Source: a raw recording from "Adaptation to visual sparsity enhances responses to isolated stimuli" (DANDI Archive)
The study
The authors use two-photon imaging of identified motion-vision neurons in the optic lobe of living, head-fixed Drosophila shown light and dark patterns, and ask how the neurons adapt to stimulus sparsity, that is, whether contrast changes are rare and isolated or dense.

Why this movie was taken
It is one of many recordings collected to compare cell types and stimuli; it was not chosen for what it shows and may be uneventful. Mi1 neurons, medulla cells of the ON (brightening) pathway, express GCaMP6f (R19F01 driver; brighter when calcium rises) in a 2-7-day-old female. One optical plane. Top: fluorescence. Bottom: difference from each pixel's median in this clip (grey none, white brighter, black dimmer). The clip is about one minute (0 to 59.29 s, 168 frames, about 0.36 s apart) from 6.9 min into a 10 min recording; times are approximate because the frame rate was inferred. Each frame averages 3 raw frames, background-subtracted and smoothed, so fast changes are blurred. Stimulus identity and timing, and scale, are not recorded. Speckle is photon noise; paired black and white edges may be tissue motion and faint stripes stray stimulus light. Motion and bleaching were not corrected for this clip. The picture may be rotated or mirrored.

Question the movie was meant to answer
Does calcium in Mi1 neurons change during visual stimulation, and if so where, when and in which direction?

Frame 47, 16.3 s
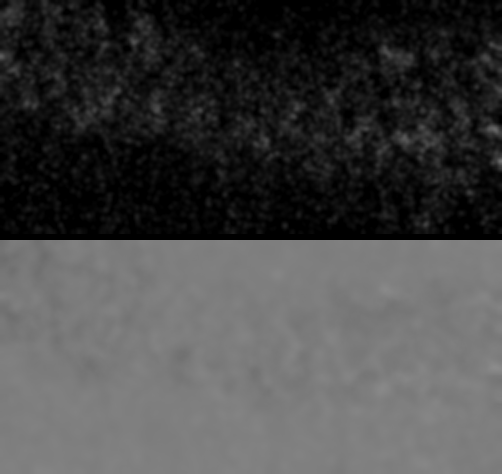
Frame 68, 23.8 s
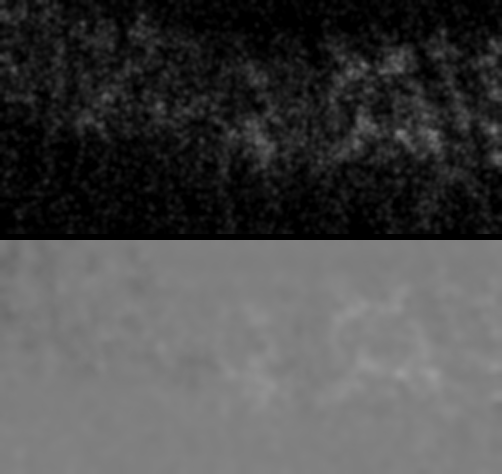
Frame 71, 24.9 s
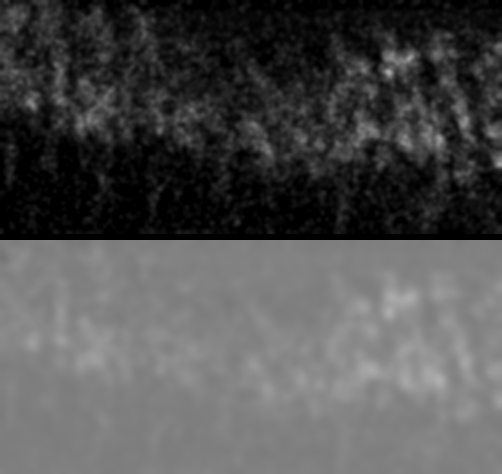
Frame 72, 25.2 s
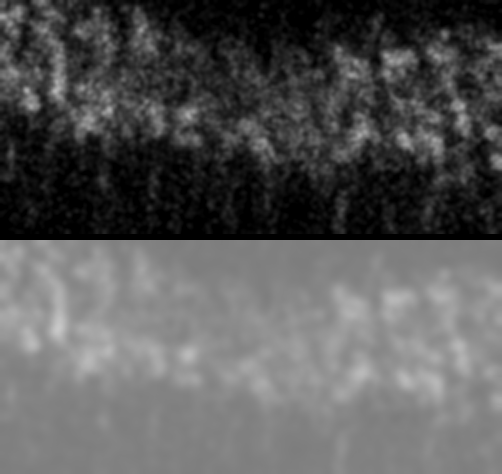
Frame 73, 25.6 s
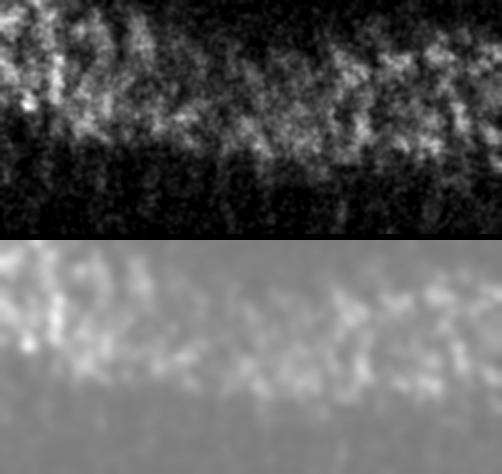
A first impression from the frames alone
Activity regime changes at roughly 15 s intervals (about 9.9, 24.9, 39.9 and 55.0 s). Seen: surges that repeat about every 2 s end after 9.9 s; low activity with small local clusters follows until 24.9 s; a population-wide plateau runs from 24.9 to 39.8 s; the band is nearly silent until 54.7 s; at 55.0 s the whole band steps up with local responses on top. The four boundaries are about 15 s apart, which the notes did not point out. Inference: these are probably stimulus blocks, each setting a different population mode (periodic, sparse and local, dense and sustained, silent, raised with local events). If so, the local block and the plateau may be sparse and dense stimuli, and the silent block may be darkening or OFF stimulation. Block identities are guesses, and one clip gives only a few boundaries.

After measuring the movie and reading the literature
Fly visual cells switch activity every 15 seconds
Calcium in the fly's Mi1 visual cells jumps between bursting, patchy, strongly raised and quiet states about every 15 seconds, and three of three other mid-recording movies fit the same 15-second clock, so the experimenters' stimulus programme, although its log is not available, is very probably doing the switching.

What cannot be tested comes first: there is no stimulus log, only one minute of each recording, and the source paper could not be opened. Stimulus control is therefore inferred from timing.

Mi1 neurons signal brightening in the fly's medulla. In this minute the band passes through five states, and four of four boundaries named by the first reader are present. Segmentation into five, without an assumed period, cuts at 10.6, 25.2, 40.8 and 55.0 s; first changing frames lie 42, 43 and 42 frames apart, about 15 s. The states are whole-band surges (distant correlation 0.73), faint patchy events (0.12), a plateau in all regions with dF/F 5.8, near silence, and a raised level with local events. Motion is small, saturation negligible, and the plateau decays with a time constant near 0.5 s.

Two details needed correction. The surges are only partly regular (2.1, 2.1, 2.1, 0.7, 1.8 s), and the one at 9.9 s is mostly at the left, so it may belong to the changeover.

Does the timing belong to the fly or the experiment? In three of three other mid-recording flies, whole-band synchrony follows 15 s blocks at the main movie's phase better than chance (p 0.0006 for random phases, 0.0016 for rolled traces), and a scan leaving the main movie out peaks at 14.9-15.0 s. Two of the three are convincing alone; the third is not. Separate flies are not expected to share a phase unless the stimulus computer sets it. Clip starts are not whole blocks apart, so excerpting cannot explain it, nor can averaging three frames. Against this, intensity changes alone prefer 16.7 s, about half that period fits synchrony nearly as well, and BIC adds off-clock cuts in two clips. The two first-minute clips show seven 2.01 s flashes and no 15 s clock.

The block reading is supported; the block labels are untested. Patchy could be sparse and plateau dense, but a sustained bright field would also give a plateau. OFF stimulation for the quiet block is doubtful, since the abstract says sparse stimuli of either sign activate early ON and OFF neurons.

Sustained Mi1 calcium that ends with the light is published for 5 s flashes (PMC13211874). What is left is one plateau that climbs for several seconds (thirds 72, 85, 76) under an unknown stimulus. The finding mostly recovers the experimental schedule: reliable, but ordinary.

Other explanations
1. Patchy block is a sparse stimulus and plateau a dense one (first reader): about 40%, untested. For: the source contrasts sparse and dense. Against: a sustained bright field or other continuing ON drive would also give the plateau; the surging block could equally be the dense or full-field case.
2. Quiet block is darkening or OFF stimulation: about 25%, untested. For: Mi1 is an ON cell. Against: the source abstract says sparse stimuli of both signs activate early ON and OFF neurons, so a sparse dark block should not be silent; a rest epoch or dense dark pattern fits.
3. Real epoch length 7.5 s with repeats: about 5%. It fits the boundaries equally, but no main-clip change was found near 32.4 s or 47.5 s.
4. Internally generated states: under 3%. Separate flies share the phase.
5. Motion, focus or stray light: under 5%. Small shifts, column-shaped signal, 0.52 s decay; uniform stray light is not excluded.
6. Excerpting, averaging or frame-rate error: under 2%. Clip starts lie 7.57, 11.36 and 2.52 blocks from the main start, not whole numbers. Averaging 3 raw frames blurs 0.36 s and could not make 15 s states. A rate error rescales seconds but not the shared frame clock.

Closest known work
Nearest opened: PMC13211874 (passages). GCaMP6f in Mi1, full-field 5 s ON and 5 s OFF flashes: a transient, then a sustained plateau, back to baseline at light offset. Same: sustained Mi1 calcium ending with a fall to baseline. Differs: here the raised state lasts 15 s and the stimulus is unknown. Left as new: only the slow build-up, seen once.
PMC10522332 (passages): two-photon imaging at 930 nm, 6-13 Hz, responses averaged over trials of each stimulus type. Same kind of trial-based set-up; gratings and T4, T5 and lobula plate cells, no sparsity.
PMC8371135 (passages): gratings 4 s with 4 s grey between; Tm9 with 0.5 Hz flickering bars. Same: timed visual epochs; different cells and timing.
PMC11450186 (not opened, abstract): luminance gain control in transmedullary neurons; different question.

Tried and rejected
Intensity-pattern change score folded on 15 s: pooled p 0.01, but one of three clips null and 16.7 s preferred when the main movie was left out; not relied on. A pooled scan including the main movie gave 15.0 s but the main movie dominates it. Synchrony segmentation depended on segment number, so a uniform test with random-phase and rolled-trace nulls was added. That test in the main clip itself is unremarkable (12% of phases do as well), because most of its boundaries are changes of level rather than of synchrony. In first-minute clips the change score found clear responses but no 15 s clock.

